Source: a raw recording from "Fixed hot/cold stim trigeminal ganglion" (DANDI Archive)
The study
Two-photon calcium imaging in larval zebrafish while flowing water is warmed and cooled in a fixed sequence, targeting the trigeminal ganglion, which holds the somatosensory neurons of the head. The description also names the lateral hypothalamus.

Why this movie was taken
It is one of several planes per fish, each with its own run, collected to sample neuronal responses to temperature; it was not chosen for what it shows. Fish 49, 5 days old, nac -/-; Elavl3-H2B:GCaMP6s; plane index 1. The indicator sits in neuronal nuclei and brightens as calcium rises. The file name says 'vglut', possibly an unlisted second label. Single panel, no structures labelled; neighbouring brain and ganglia may be in the field. 198 frames, 5.4 s averaged each, 0-1073 s; 0.434 µm pixels (field about 167 µm). Brief events are blurred; motion and bleaching are uncorrected, and sideways or depth shifts can mimic activity. Contrast is fixed; orientation may be rotated or mirrored. Approximate temperatures (°C): 25 at 0 s, 19 at 79, 25 at 105-137, 30 at 162-176, 29 at 197, 34 at 227, 32 at 255-320, 19 at 416-509, 25 at 544-628, 32 at 662-733, 25 at 811-867, 18-19 at 924-971, 29 at 1010-1023, 26 at 1053, 30.5 at 1073.

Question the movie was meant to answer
Does nuclear calcium signal in these neurons change with water temperature, and if so, in which cells and when?

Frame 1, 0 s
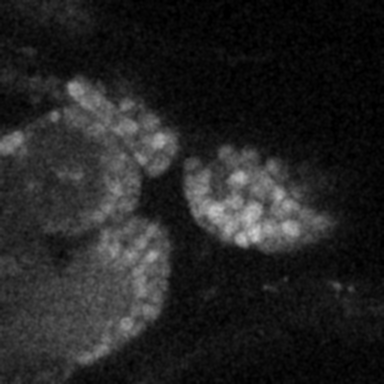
The compact, tapering cluster of neurons standing apart from the brain is probably the trigeminal ganglion, judging by its isolated position and densely packed nuclei. Beside it, brain neurons form rounded lobes with a nuclear rim around a dim interior, which is probably neuropil, since a histone-tethered indicator leaves axons and dendrites largely dark. A smaller cell group lies against the brain margin; it could be another ganglion or brain tissue, and this plane alone does not settle it.

In larval zebrafish, trigeminal neurons send free endings into the head skin and central axons into the hindbrain. Warming or cooling can gate thermosensitive channels, such as TRP channels, in those endings; the resulting spikes let calcium into the cell body, and some reaches the nucleus, where GCaMP6s reports it slowly. The coming temperature swings, about 18 to 34 °C, should test which neurons follow heat, cold, or the change itself.

At 25 °C, before the first cooling, the ganglion's neurons already differ: several nuclei deep in the cluster and along one edge are bright, while others are dim. That could reflect ongoing activity, but unequal indicator expression or focal depth would look the same, so each nucleus must serve as its own baseline.

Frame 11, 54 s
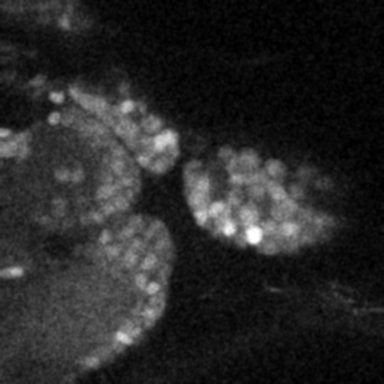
Before the water has cooled by much, one neuron in the brain's lower lobe fires a strong, self-limited burst. Its nucleus is ordinary at 16 s, intensely bright from 22 to 44 s, then close to its neighbours again by 54 s. The tissue around it keeps its place, so calcium flooding in and being cleared explains this better than movement. At onset the water is only about half a degree below 25 °C, and the cell fades before the coldest point, so spontaneous or circuit-driven firing fits better than a reading of cold. A second neuron farther along the rim brightens from about 38 s and stays raised.

In the ganglion, two nuclei at the brain-facing lower edge are bright by 11–16 s and remain so. Sustained firing by cold-sensitive afferents would fit, but nuclei across the whole field rearranged between 0 and 11 s, probably a depth shift, so their onset is uncertain. Most ganglion neurons show no clear cooling response, and the 0 s frame is a poor baseline.

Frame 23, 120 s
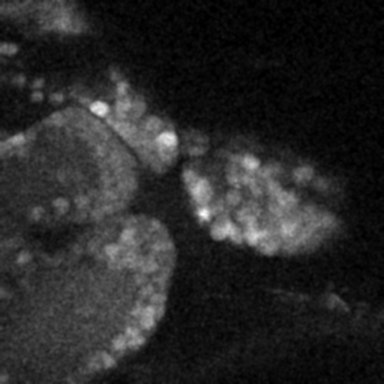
During the coldest stretch and the start of rewarming, a few neurons brighten in step with the cold while others fire alone. In the small group against the brain, one outer nucleus climbs from 54 s, is brightest at 76–82 s at about twice its earlier level, and is dim by 98 s as the water rewarms, while its neighbours hold their places. That fits a cold-driven cell, though one cycle cannot exclude coincidence. In the ganglion, a neuron on the outer edge, away from the brain, rises modestly over the same time, by about 40% at 76–82 s, and is back near its start by 98 s. An upper-lobe brain neuron flares at 76–82 s and is over by 87 s, probably a brief spike burst. The second lower-lobe rim neuron fades by about 65–71 s, then flares again at 93–103 s during rewarming, so low temperature alone does not explain it.

The ganglion's brightest edge neuron remains bright through 98 s, weakening a simple cold readout, although slow nuclear calcium clearance could prolong it. From 109 s, nuclei rearrange in the brain and ganglion together, indicating a depth shift, so the newly bright cells and the edge neuron's dimming cannot be read as warming responses.

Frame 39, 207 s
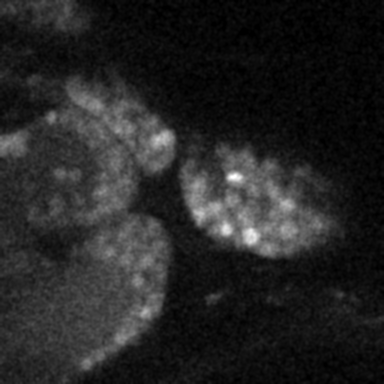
As the water warms from 25 °C to about 30 °C, an inner neuron of the ganglion gives the best warming candidate so far. Its nucleus brightens by 147 s and is strong at 153–158 s, fades as the tissue moves through depth at 169–191 s, and is intense again by 207 s when its plane returns. In similar planes at 19–25 °C the same nucleus was only about half as bright, so refocusing alone does not account for it. Heat-gated channels in its skin endings could drive the firing, but the depth shift hides whether it stays active between.

One neuron in the gap between the small brain-side group and the ganglion fires a short burst. It is faint at 120 s, brighter by 136 s, strongest at 158 s and already weaker at 163 s, then dim by 169 s though the water stays near 30 °C. A transient heat-driven burst could produce that, but its rise begins before clear warming, so spontaneous firing remains possible. Where the arrangement at 180–191 s resembles that at 120–136 s, the ganglion shows no general brightening, so mild warming does not visibly recruit most of these neurons.

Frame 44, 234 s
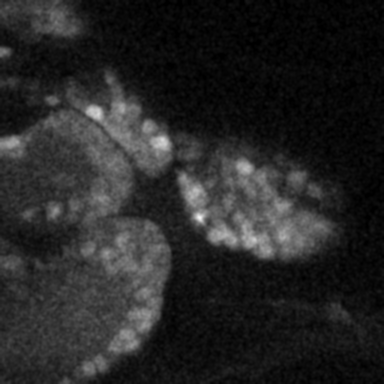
As the water warms toward its 34 °C peak, several brain neurons fire within seconds of one another, the closest yet to a group response. One neuron on the inner side of the upper lobe's rim brightens at 212 s while its surroundings hold steady. By 218 s an adjacent neuron has joined it, and cells at the far inner end of this lobe flare too. The rim pair and a third neighbour are bright at 223 s but dim by 229 s, near peak heat; the inner-end cells fade more gradually. Shared input from warmth-sensitive afferents could drive this, but so could a spontaneous burst or arousal and movement. The first rim neuron lies where a cell flared at 76–82 s in the coldest water, which weakens a purely heat-driven reading.

In the ganglion, the warm-linked inner neuron is most intense at 212 s, dims at 218 s and is gone by 223 s, just as nuclei rearrange across brain and ganglion. In an adjacent plane of this fish, recorded in a separate run, a nucleus in the matching place is intense through the same peak, so this neuron has probably left the plane rather than stopped firing. The same shift means the newly bright edge neurons are not evidence of heat recruitment.

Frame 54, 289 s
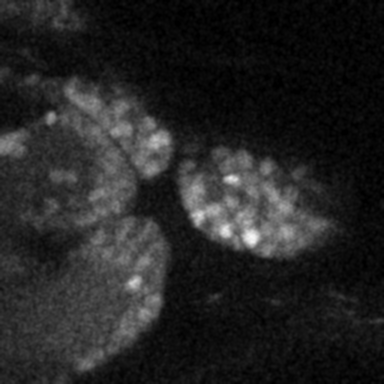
As the water eases from its 34 °C peak to a 32 °C hold, three neighbouring lower-lobe brain neurons fire in a staggered way. The rim neuron switches on by 251 s, while its surroundings still match 245 s, stays intense to 272 s and has faded by 289 s. The innermost brightens modestly at 251 s and again at 289 s. Between these two, a third fires sharply at 278 s; it sits where the first burst of the recording occurred at 22–49 s. The first onset precedes the refocusing, so calcium entry is likely. The hold itself is nearly steady, so spontaneous or circuit-driven firing explains such brief, offset bursts better than temperature.

In the ganglion, nuclei rearrange between 251 and 261 s as the tissue returns to its earlier plane, so the newly prominent lower-edge neurons are probably newly in focus. The inner neuron that brightened during warming reappears with them and builds to 289 s, above its level in similar planes at cooler temperatures, which supports warmth-linked firing. A smaller inner nucleus beside it is bright at 261 and 278 s but not at 272 or 289 s; the plane is steady by then, so repeated short bursts are likelier than refocusing. Most of the ganglion shows no response to sustained warmth.

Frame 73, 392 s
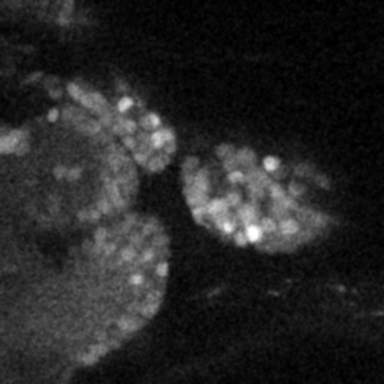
As the water cools from 32 °C toward 19 °C, one neuron on the ganglion's outer edge, away from the brain, gives the clearest cold-related response there so far. Its nucleus is ordinary through 338 s, rises by 376 s and is intense at 392 s, while most neighbours brighten little. It rose modestly in the first cooling too. Cold-gated channels in its skin endings could drive such a build-up, with slow nuclear calcium extending it. In the small brain-side group, an outer nucleus also rises by 376 s, at the place that brightened during the first cooling, and a second joins it by 392 s. Gradual depth drift could add to all three, but two coolings now agree for the first two cells.

Deep in the ganglion, the warm-linked inner neuron is strongest at 321–349 s, late in the warm hold and as cooling starts, then fades with falling temperature to near its cool-water level by 381 s. Its smaller neighbour is bright from 300 to 327 s and gone by 338 s. Heat-driven firing that lapses on cooling fits both. Another inner neuron flares at 332 s alone, probably a spontaneous burst. The brightest lower-edge neuron stays intense in warmth and cooling, favouring tonic activity or high expression. In the lower brain lobe, a rim neuron flares at 332–349 s and partly fades, and the innermost of the earlier trio brightens again by 387–392 s.

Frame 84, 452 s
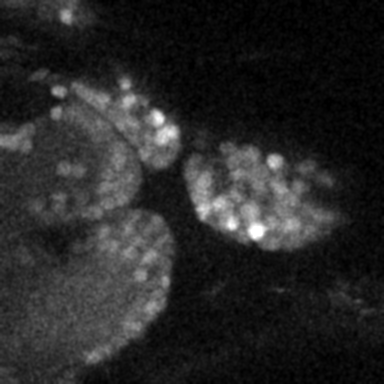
The outer-edge ganglion neuron now behaves like an adapting cold-sensitive afferent. Its nucleus keeps brightening as cooling finishes, is most intense at about 414-425 s as the water reaches 19 °C, and dims from 441 s although the water stays cold. Cold-gated channels in its skin endings could fire hardest while temperature falls and then adapt, with slow nuclear calcium clearance trailing behind. The lower-edge neuron stays intense throughout, so general dimming is not the cause, but nuclei newly appearing in the upper brain lobe by 441-452 s show some depth drift, which may exaggerate the fall.

In the small brain-side group, the first outer nucleus stays bright to 430 s and then fades, while its neighbour and a pair near the group's tip look brightest at 452 s. Sequential cold responses are possible, but the same drift could explain this handover.

In the lower brain lobe, the inner neuron dims by 403 s, flares again at 425-430 s and fades, so its repeated bursts spanning warm, cooling and cold water favour spontaneous or circuit-driven firing over a temperature readout.

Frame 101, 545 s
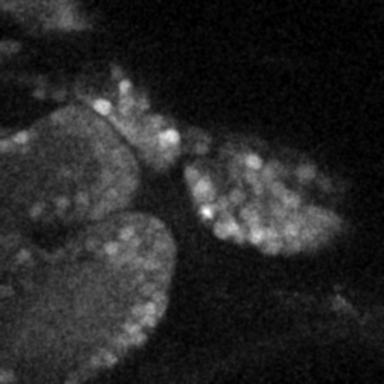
During the long 19 °C hold, the outer-edge ganglion neuron keeps losing nuclear calcium, fading from 452 to 485 s and then staying near its neighbours' level to 512 s. The surrounding nuclei now keep their places, so this later decline is unlikely to be refocusing and strengthens the adapting cold-afferent reading. Cold-gated current in its endings could be falling, with slow nuclear clearance stretching the decay. In the small brain-side group, the outer nucleus beside the tip pair stays bright to 468 s and dims by 485 s, while the pair stays raised. That could be a second, later-adapting cold response.

Other neurons fire briefly in steady cold: one at this group's apex flares at 468 s, and one near the top of the lower brain lobe at 485 s, gone by 512 s. Spontaneous or circuit-driven bursts fit these best. A lower-lobe rim neuron switches on at 517 s, early in rewarming, and has faded by 539 s.

By 545 s, nuclei rearrange across brain and ganglion, a depth shift, so neither the newly bright cells nor the lower-edge neuron's apparent dimming shows a warming response.

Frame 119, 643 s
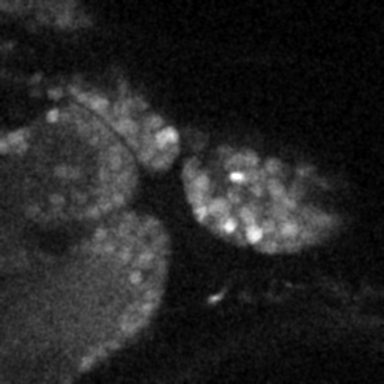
As the water leaves its 25 °C hold and warms, the inner ganglion neuron that brightened in earlier warming switches on again. Its nucleus is ordinary at 626 s, bright by 637 s and about twice its holding level at 643 s, while the surrounding neurons keep their places and their brightness, so rapid calcium entry explains it better than refocusing. It lies where a nucleus brightened at 147–158, 201–212 and 261–349 s, always in warm or warming water, so a repeatable warming response is now likelier than a spontaneous burst. Heat-gated channels in its skin endings could be driving the spikes. Most ganglion neurons have not joined it.

During the hold itself, a neuron at the apex of the small brain-side group brightens by 588–594 s, peaks at 610–616 s and is dim by 626 s. Steady temperature cannot explain that burst. The group's tip pair stays bright throughout, favouring tonic activity or high expression. The ganglion's lower-edge neuron regains prominence by 594 s as gradual drift rearranges nuclei, so that is probably refocusing.

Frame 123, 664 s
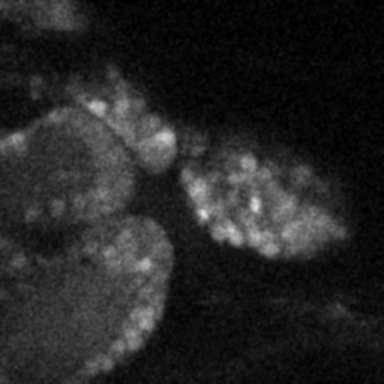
As the water warms to about 32 °C, the inner ganglion neuron fades partly before a depth shift hides it, so how long its warming response lasts cannot be read here. It is most intense at 643 s and somewhat dimmer at 648 s, but still clearly above its 25 °C level at 654–659 s; it drops out only at 664 s, when the plane has changed. In an adjacent plane of this fish, recorded in a separate run, a nucleus in the matching place is intense at 665 s of the same heating, so the loss is probably refocusing. The early dimming could reflect some adaptation. The smaller inner neuron beside it also brightens at 648–659 s, as it did in the earlier warm hold.

Another inner neuron, nearer the ganglion's centre, is indistinct at 654 s, intense at 659 s and somewhat dimmer at 664 s. Heat-gated channels could have recruited it near the 32 °C plateau, but the depth shift is under way: a thin structure outside the ganglion fades steadily, and the lower-edge nuclei dim and rearrange by 664 s. Refocusing may therefore explain this onset, as well as the newly bright nucleus in the lower brain lobe. Most ganglion neurons still show no shared warming response.

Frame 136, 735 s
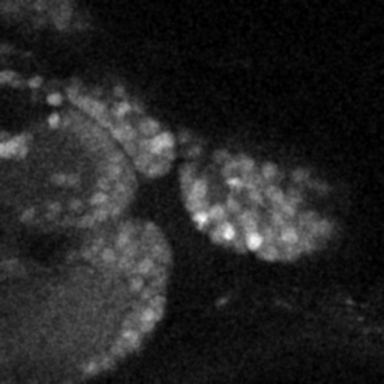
During the steady 32 °C hold, one inner ganglion neuron shows a warmth-linked signal when its plane is in view, while most of the ganglion does not respond. It is lost from 670 to 692 s while the tissue sits at another depth, reappears as the plane returns, and by 724–735 s holds about 1.4 times its brightness in similar planes at 25 °C. It is the cell that switched on at 637–643 s, so the reappearance is partly refocusing, but the raised level supports continued firing in warm water, weaker than at onset.

The central neuron that appeared at 659 s has lost its bright nuclear signal by 675 s, as has the bright neuron in the lower brain lobe. Brief bursts followed by calcium clearance are possible, but nuclei blur and rearrange across the ganglion and lower lobe, so loss of focus could explain both. A neuron near the ganglion's outer margin is brightest at 675 s and fades by 697–714 s; it too is only a weak candidate for transient firing. From 697 s the lower-edge ganglion neurons stand out again, three of them intensely by 735 s, while new nuclei resolve in the upper brain lobe. That joint change favours drift back through depth over heat recruitment. The small group's tip pair stays bright, again fitting tonic activity or high expression.

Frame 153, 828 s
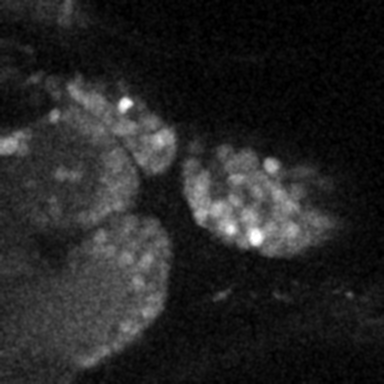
As the water cools from 32 °C to 25 °C, cold-linked neurons brighten while the warm-linked inner ganglion neuron fades, so opposite temperature signals appear in one ganglion. The inner nucleus is raised at 779 s and declines steadily to near its cool-water level by 828 s, while the nuclei around it hold steady. On the ganglion's outer edge, one nucleus rises by 812 s and is brighter still at 828 s. It lies where the adapting cold-sensitive neuron lay in the previous cooling. Repetition strengthens that reading and would mean that falling temperature can recruit it well above 19 °C. Its cold-gated channels could drive spikes, with slow nuclear calcium build-up explaining a rise that outlasts the cooling.

In the small brain-side group, the outer neuron is ordinary at 795 s but intense from 801 to 828 s, too abrupt and isolated for the gradual drift. It brightened in both earlier coolings, so a cooling-triggered response is likelier than spontaneous firing.

A neuron in the gap beside the ganglion brightens at 806–817 s and fades by 828 s, at the place that fired at 158 s, so its warming reading weakens. The lower-edge neuron nearest the brain fades from 752 to 784 s as upper-lobe nuclei also lose definition, so drift may explain its loss. The brightest lower-edge neuron persists, again suggesting tonic activity or high expression.

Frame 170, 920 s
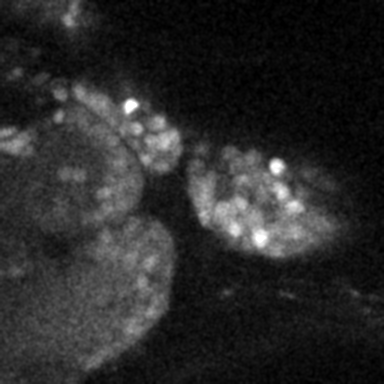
As the water holds at 25 °C and then cools toward 19 °C, two neurons lose and regain nuclear calcium in step with the temperature change. The ganglion's outer-edge neuron dims by 844-861 s, brightens from 888 s and is intense at 920 s. The small brain-side group's outer neuron stays bright to 844 s, is ordinary at 861-871 s, then climbs from 888-904 s to intense. Their neighbours hold steady through 904 s, so calcium entry fits better than refocusing. For the outer-edge cell, another cooling-linked rise strengthens the adapting cold-afferent reading, with cold-gated channels probably driving its spikes. The small-group cell has now brightened in every cooling of the recording, so a spontaneous burst is unlikely, though its input remains unknown.

Two more outer-side ganglion neurons switch on at 920 s. The field jolts slightly at that moment, but neither nucleus has been this bright in any plane so far, so a burst near the end of cooling, or one tied to movement, is likelier than refocusing alone. The gap neuron flares at 904–915 s during cooling, further weakening its warming reading, and a lower-lobe rim neuron fires briefly at 888 s.

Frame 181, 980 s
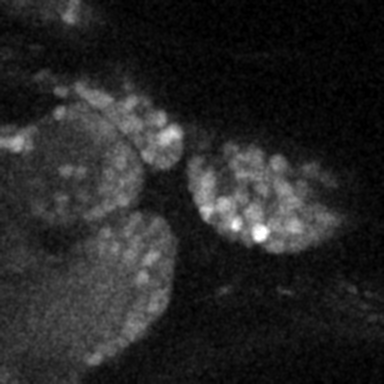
The two cold-linked neurons lose nuclear calcium while the water is still at 18-19 °C, so adaptation explains them better than a steady readout of cold. The ganglion's outer-edge neuron is most intense at 931 s, dims from 942 s and is near its neighbours by 980 s. Much of this fall precedes rewarming, and the cell and the lower-edge neuron keep their places. This repeats the earlier cold hold: cold-gated drive probably weakens, with slow calcium clearance shaping the decline. In mouse skin, cold-sensing TRPM8 fibres likewise signal the change more than the steady cold (PMC5392520). The small brain-side group's outer neuron fades sooner, mostly by 948-959 s; its input remains unknown. Its neighbour beside the tip pair behaves differently, staying modestly raised through the cold to 975 s and falling back as rewarming begins, closer to a sustained cold signal.

The two outer-side ganglion neurons are intense to 931 s and largely gone by 942 s. Because most nearby nuclei keep their places, a brief burst at the end of cooling is likelier than refocusing. An upper-lobe rim neuron also flares at 926–937 s, where cells fired in the first cooling and near peak heat.

As rewarming begins, a neuron at the upper lobe's inner end brightens at 980 s, where cells flared during earlier heating. One frame cannot establish a warming response, and the ganglion shows none yet.

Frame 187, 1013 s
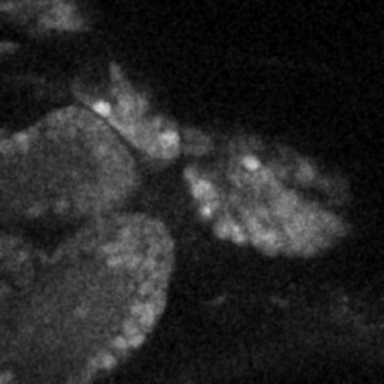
The ganglion shows no shared response as the water warms from about 19 °C toward 29 °C. Until 991 s its nuclei largely keep their places and no neuron clearly switches on, so early rewarming recruits none visibly.

From 997 s an inner neuron in the ganglion's upper part brightens, and it is prominent by 1008-1013 s. It is not the warm-linked inner neuron, and a nucleus here was just as bright at 550–577 s, when the same depth was in view at 25 °C, so refocusing explains it better than heat. The lower-edge neurons fade over the same frames, upper-lobe nuclei lose definition, new rim nuclei resolve in the lower lobe and the small group's outline changes, so a depth shift is certain; it also explains the bright nucleus at the small group's brain-side edge and takes the warm-linked neuron out of view. Such shifts have accompanied several warmings, in neighbouring planes of this fish too, so heat itself probably displaces the tissue and can mimic heat responses.

The upper lobe's inner-end neuron is already weaker at 986 s and ordinary by 991 s, so its flare was brief and a warming response remains unproven.

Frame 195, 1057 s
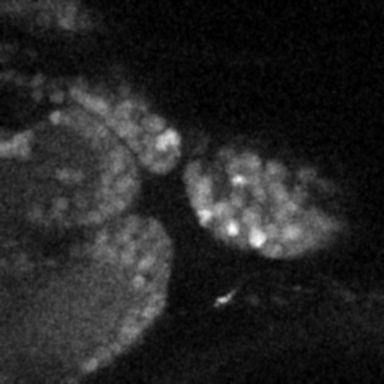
As the water eases from about 29 °C toward 26 °C, one neuron in the gap beside the small brain-side group fires briefly. Its nucleus is indistinct at 1035 s, bright at 1040 s and lost by 1051 s, while the nuclei around it barely change at onset. Rapid calcium entry fits that onset best, although its loss coincides with refocusing. It lies closer to the small group, several micrometres from the gap cell that fired at 158, 812 and 910 s, so it is probably a different neuron, and a spontaneous burst remains as likely as a cooling response.

The upper inner ganglion neuron and the small group's brain-side edge neuron stay bright through 1040 s, into the cooling, then disappear only as the tissue shifts. That favours tonic activity or high expression over heat-driven bursts.

By 1051–1057 s, the lower-edge ganglion neurons, upper-lobe nuclei and the thin structure outside the ganglion return together. This is a depth shift, not shared cold recruitment, and its reversal on cooling modestly supports thermal displacement of the tissue. The warm-linked inner ganglion neuron returns with them, and by 1057 s, as the water starts to warm again, it is nearly twice as bright as in similar planes in cooler water.

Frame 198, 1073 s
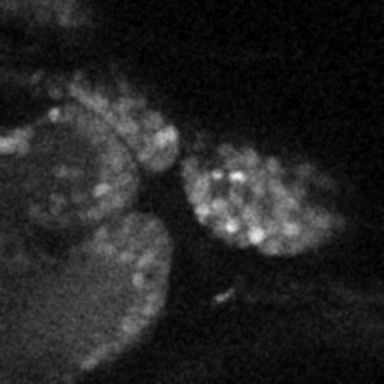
As the water warms from about 26 to 30.5 °C, the warm-linked inner ganglion neuron brightens again. Its nucleus strengthens from 1057 s to 1068 s, to about twice its level in the same plane at 18–25 °C, while the neurons around it stay steady. This repeats its rises in the earlier warmings, so heat-gated channels in its skin endings are a reasonable, though untested, cause. A smaller inner neuron beside it, inconspicuous until 1068 s, switches on at 1073 s. It was active before only in warm water, at 261–332 and 648–659 s, which makes it a second, weaker warming candidate. A depth shift has begun in that last frame, so its onset cannot be fully separated from refocusing.

An upper-lobe rim neuron in the brain also brightens at 1073 s. Cells here flared in the 34 °C heating, but also in cold at 76–82 and 926–937 s, so heat does not explain it specifically. Most ganglion neurons do not join.

Across the recording, the outer-edge neuron's repeated, adapting responses to cooling and the inner neuron's repeated rises in warming are the two clearest temperature-linked signals in the ganglion.

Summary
Trigeminal somatosensory neurons send free endings into the head skin and axons into the hindbrain. Temperature can gate channels in those endings, and spiking raises calcium, which nuclear GCaMP6s reports slowly. In the cluster that is probably this ganglion, most neurons showed no clear response of their own.

One outer-edge neuron brightened with cooling. It rose modestly at 76-82 s, strongly from 376 s to a peak at about 414-425 s, then faded by 485 s in unchanging cold. It rose again at 812-828 s and at 888-931 s, fading by 980 s before much rewarming. An outer neuron in the small brain-side group brightened in all four coolings (54-87, 376-430, 801-850 and 904-948 s).

One inner ganglion neuron did the opposite. It brightened in warm or warming water at 147-158, 201-212, 261-349, 637-659, 719-779 and 1057-1073 s, and faded as the water cooled. Brain neurons fired scattered bursts, with a loose group at 212-223 s. A lower-edge ganglion neuron stayed bright whenever in focus. Depth shifts, often during heating, limited comparisons.

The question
Yes, in a few cells. Cooling raises nuclear calcium in one ganglion neuron and one brain-side neuron, well beyond their level in similar planes. The outer-edge cell is intense at 920 s but ordinary at 0, 643 and 1073 s.

Warming raises it in one inner ganglion neuron. At 637-643 s it reaches about twice its 25 °C level with no change around it, and it stays above plane-matched cooler frames in each warm period when in view. A nucleus at the matching place in an adjacent plane of this fish is also brighter in warm water than at 25 °C. The field as a whole, neuropil included, is slightly dimmer in warm water, in another fish too, so this cell runs against that trend. Its gaps at 165-196, 223-251, 665-692 and 1000-1046 s coincide with refocusing, so its full time course is unknown.

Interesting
1. The outer-edge neuron probably signals falling temperature rather than absolute cold. It responds to cooling from 32 to 25 °C and fades at 19 °C. I am moderately sure. Test it with cooling steps of varied rate and end point, volumetric tracking, and a cytoplasmic indicator.

2. The small-group outer neuron may belong to a second cooling-sensitive population, perhaps in another cranial ganglion, or receive trigeminal input. An adjacent plane of this fish shows several cells of this group brightening during the long cooling, so the response is not confined to one cell. Its identity is open. Anatomical markers would place it, and trigeminal ablation would separate direct sensing from relayed input.

3. The inner ganglion neuron is probably a warmth-sensitive afferent, firing hardest while temperature rises and staying partly raised at 32 °C. A smaller neighbour, strongly active only in warm water, may be another. I am fairly confident of the link to warmth, less of its time course. Repeated heating tracked in depth would test it. By contrast, the upper-lobe rim neurons that flared at 212-223 s also fired in cold at 76-82 and 926-937 s, so arousal or movement may explain them better.

